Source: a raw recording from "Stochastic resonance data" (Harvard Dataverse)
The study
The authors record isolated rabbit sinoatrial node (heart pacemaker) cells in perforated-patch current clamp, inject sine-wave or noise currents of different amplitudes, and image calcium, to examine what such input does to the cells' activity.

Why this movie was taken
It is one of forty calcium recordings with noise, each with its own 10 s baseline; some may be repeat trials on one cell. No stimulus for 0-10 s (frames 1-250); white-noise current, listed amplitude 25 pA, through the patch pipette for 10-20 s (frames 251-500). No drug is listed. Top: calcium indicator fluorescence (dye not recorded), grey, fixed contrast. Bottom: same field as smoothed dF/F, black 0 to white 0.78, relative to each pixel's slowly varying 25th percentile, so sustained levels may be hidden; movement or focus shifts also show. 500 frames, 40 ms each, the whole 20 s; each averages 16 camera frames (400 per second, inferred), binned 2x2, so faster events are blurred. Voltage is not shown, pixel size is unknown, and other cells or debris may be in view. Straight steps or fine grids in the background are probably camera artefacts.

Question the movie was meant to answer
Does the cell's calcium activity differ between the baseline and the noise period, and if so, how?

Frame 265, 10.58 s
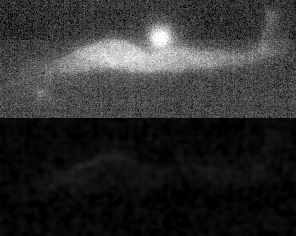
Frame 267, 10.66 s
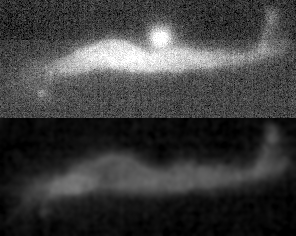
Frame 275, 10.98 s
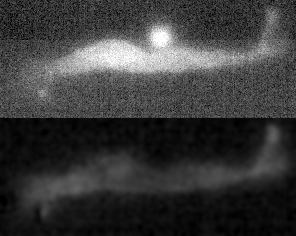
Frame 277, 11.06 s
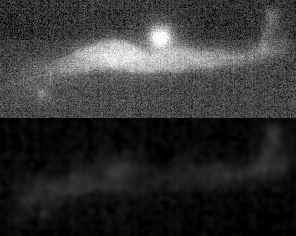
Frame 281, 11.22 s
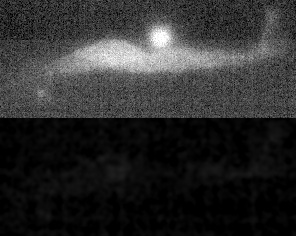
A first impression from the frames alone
Small events between the first two beats fall close to multiples of about 0.35 s, as if a hidden pacemaker rhythm were skipping most cycles. Seen: small interior calcium events were noted at about 12.31, 13.03, 13.31, 14.03, 14.72 and 15.06 s. The gaps are about 0.72, 0.28, 0.72, 0.69 and 0.34 s, so all six events lie within roughly one 40 ms frame of a 0.345 s grid. The first beat (10.58 s) lies about five such cycles before the first small event, and the second and third beats are about nine cycles apart. The second beat does not fit the same grid: it comes about 0.1 s late. A single-frame spot at 12.91 s also does not fit. Known: isolated rabbit pacemaker cells often beat at a few hertz, and subthreshold oscillation can give skipped-beat patterns. Inference: the cell may hold a subthreshold clock near 3 Hz that noise occasionally makes visible, rather than producing memoryless threshold crossings. The grid was found after the fact in very few events, so it is only a lead.

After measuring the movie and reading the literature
Small calcium events follow the noise, not a clock
Six faint calcium flickers in a nearly silent heart pacemaker cell looked as if they kept a hidden rhythm, but five of the six recur at nearly the same moments in at least one of two other cells given noise current, so their timing probably comes from a reused noise waveform, which was not itself available to check.

The cell in recording 617 is quiet before noise and beats three times during it. Between the first two beats the first reader saw six faint interior events and proposed a hidden clock of about 0.35 s that skips most cycles. The decisive test, comparing injected current and voltage, cannot be run on these movies.

The events are real. A calcium-template fit with movement terms, searched blind to timing, found all six above 4 MAD and none in the baseline. They fill the cell body rather than tracing its moving edge.

The clock is not supported. The best period is 0.342 s, with residuals up to 51 ms. With period chosen after the fact, random sets do as well in 2-28% of cases, depending on assumptions. Power near 2.9 Hz is raised (p = 0.002), but 1.1 Hz is equally strong and the autocorrelation is flat at 0.34 s. Beats and the weak events at 10.10 and 18.0 s do not share one phase.

Other recordings suggest a better answer. Five of the six small events have an onset within 40 ms in at least one of two other cells (578; 574), against p = 0.004 for shifted times; at 80 ms it is still five of six but p = 0.09. All three beats have a match within 80 ms in both. Trace slopes correlate during noise (0.47 and 0.60, above every other time shift) and not in the baselines (0.00 and 0.08). With beat times masked, 617 and 578 still correlate (0.38). A faint flicker in 617 near 12.3 or 14.0 s is a full beat in 578.

Could clocks in several cells be reset by noise onset? Inside this window the other cells' onsets do partly share the grid phase. But shifting traces by whole grid cycles destroys the match, so the cells share which cycles are skipped. A common input explains that; independent clocks do not.

Against this reading: 13.23 s matches nothing, 12.99 s is undetected in 578, the other cells have extra onsets, 576 matches only before it starts firing regularly (whole-period p = 0.065), and the two continuously firing cells, 614 and 601, do not share 617's times. Frame averaging blurs timing but could not align separate recordings only during noise.

Seen: shared timing in three cells. Inferred: one noise waveform was reused and its slower depolarizing swings evoke a small response or a beat according to excitability.

The source paper (PMC13174630) reports noise-amplified subthreshold calcium and, in a model, release peaks aligned with low-frequency current. I found no mention of a reused waveform or shared timing; the Supplement was unavailable. Reliable timing under repeated input is known in neurons (PMC3475656). If the waveforms match, these recordings are a repeat-stimulus experiment and not independent noise samples.

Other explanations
1. Hidden about 3 Hz clock inside this cell (about 5%). For: loose grid, 2.9 Hz power p 0.002, some nulls as low as p 0.02. Against: post-hoc period, other nulls to 0.28, beats and extra events off phase, no autocorrelation peak at 0.34 s, none in baseline, shared skips in other cells.
2. Clocks in several cells reset by noise onset (about 5%). For: in 11.3-15.45 s, onsets in 578 (7) and 574 (9) share the grid phase (R 0.80 and 0.56, offset 0.08 and 0.03 cycle); this is partly because they are the same events. Against: independent clocks would not skip the same cycles, and grid-multiple shifts destroy the match.
3. Resonant filtering of shared noise (part of the best explanation; about 30% that it contributes to the near-grid). The paper reports resonance near 2 Hz; not testable without current and voltage.
4. Spontaneous release unrelated to noise (about 8% for the set; plausible for 13.23 s alone). Against: 0 baseline events, shared timing.
5. Movement, camera or processing (about 2%). The events fill the interior with movement fitted out. Frame averaging (40 or 50 ms) blurs onset times, and slow high-passing creates some undershoot, but neither can align separate recordings during noise and not in baseline.

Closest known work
PMC13174630 (opened; nearest): same deposit, same noise-amplified subthreshold calcium and voltage signals. Left as new: timing of small events and beats shared between separate cells, not described in the passages read.
PMC3475656 (opened, passages): cortical neurons given the same fluctuating current repeatedly fire reliable, precisely timed spikes. Same principle; neurons and voltage, not pacemaker calcium.
PMC3695077 (opened, passages): rabbit sinoatrial cells; local calcium releases timed from the preceding beat predict cycle length. Spontaneously beating cells, no noise; background for the clock reading.
PMC1828624, PMC3240449, PMC9059386, PMC8063038: search abstracts only, not opened.

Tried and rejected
Simple interior dF/F with 4 MAD threshold: found only the beats because slow drift inflated the noise estimate. Grid extended to beats and extra events: failed. 3 Hz in baseline with injected-sine control: none. Grid over 11.3-18.4 s: R at 0.342 s 0.39 in 574 and 0.27 in 578; their own best periods 0.404 s (p 0.06) and 0.300 s (p 0.10). Corrected on re-check: inside 11.3-15.45 s both do partly share the grid phase. 617 against 614 or 601: none; 617 and 614 gave 0.22 (p 0.03) in the baseline, a chance-level warning for single pairs. 574 and 614 during noise 0.29; 576 and 614 0.65, both then firing near 2 Hz, so weak. Duplicate frames in 617: none.

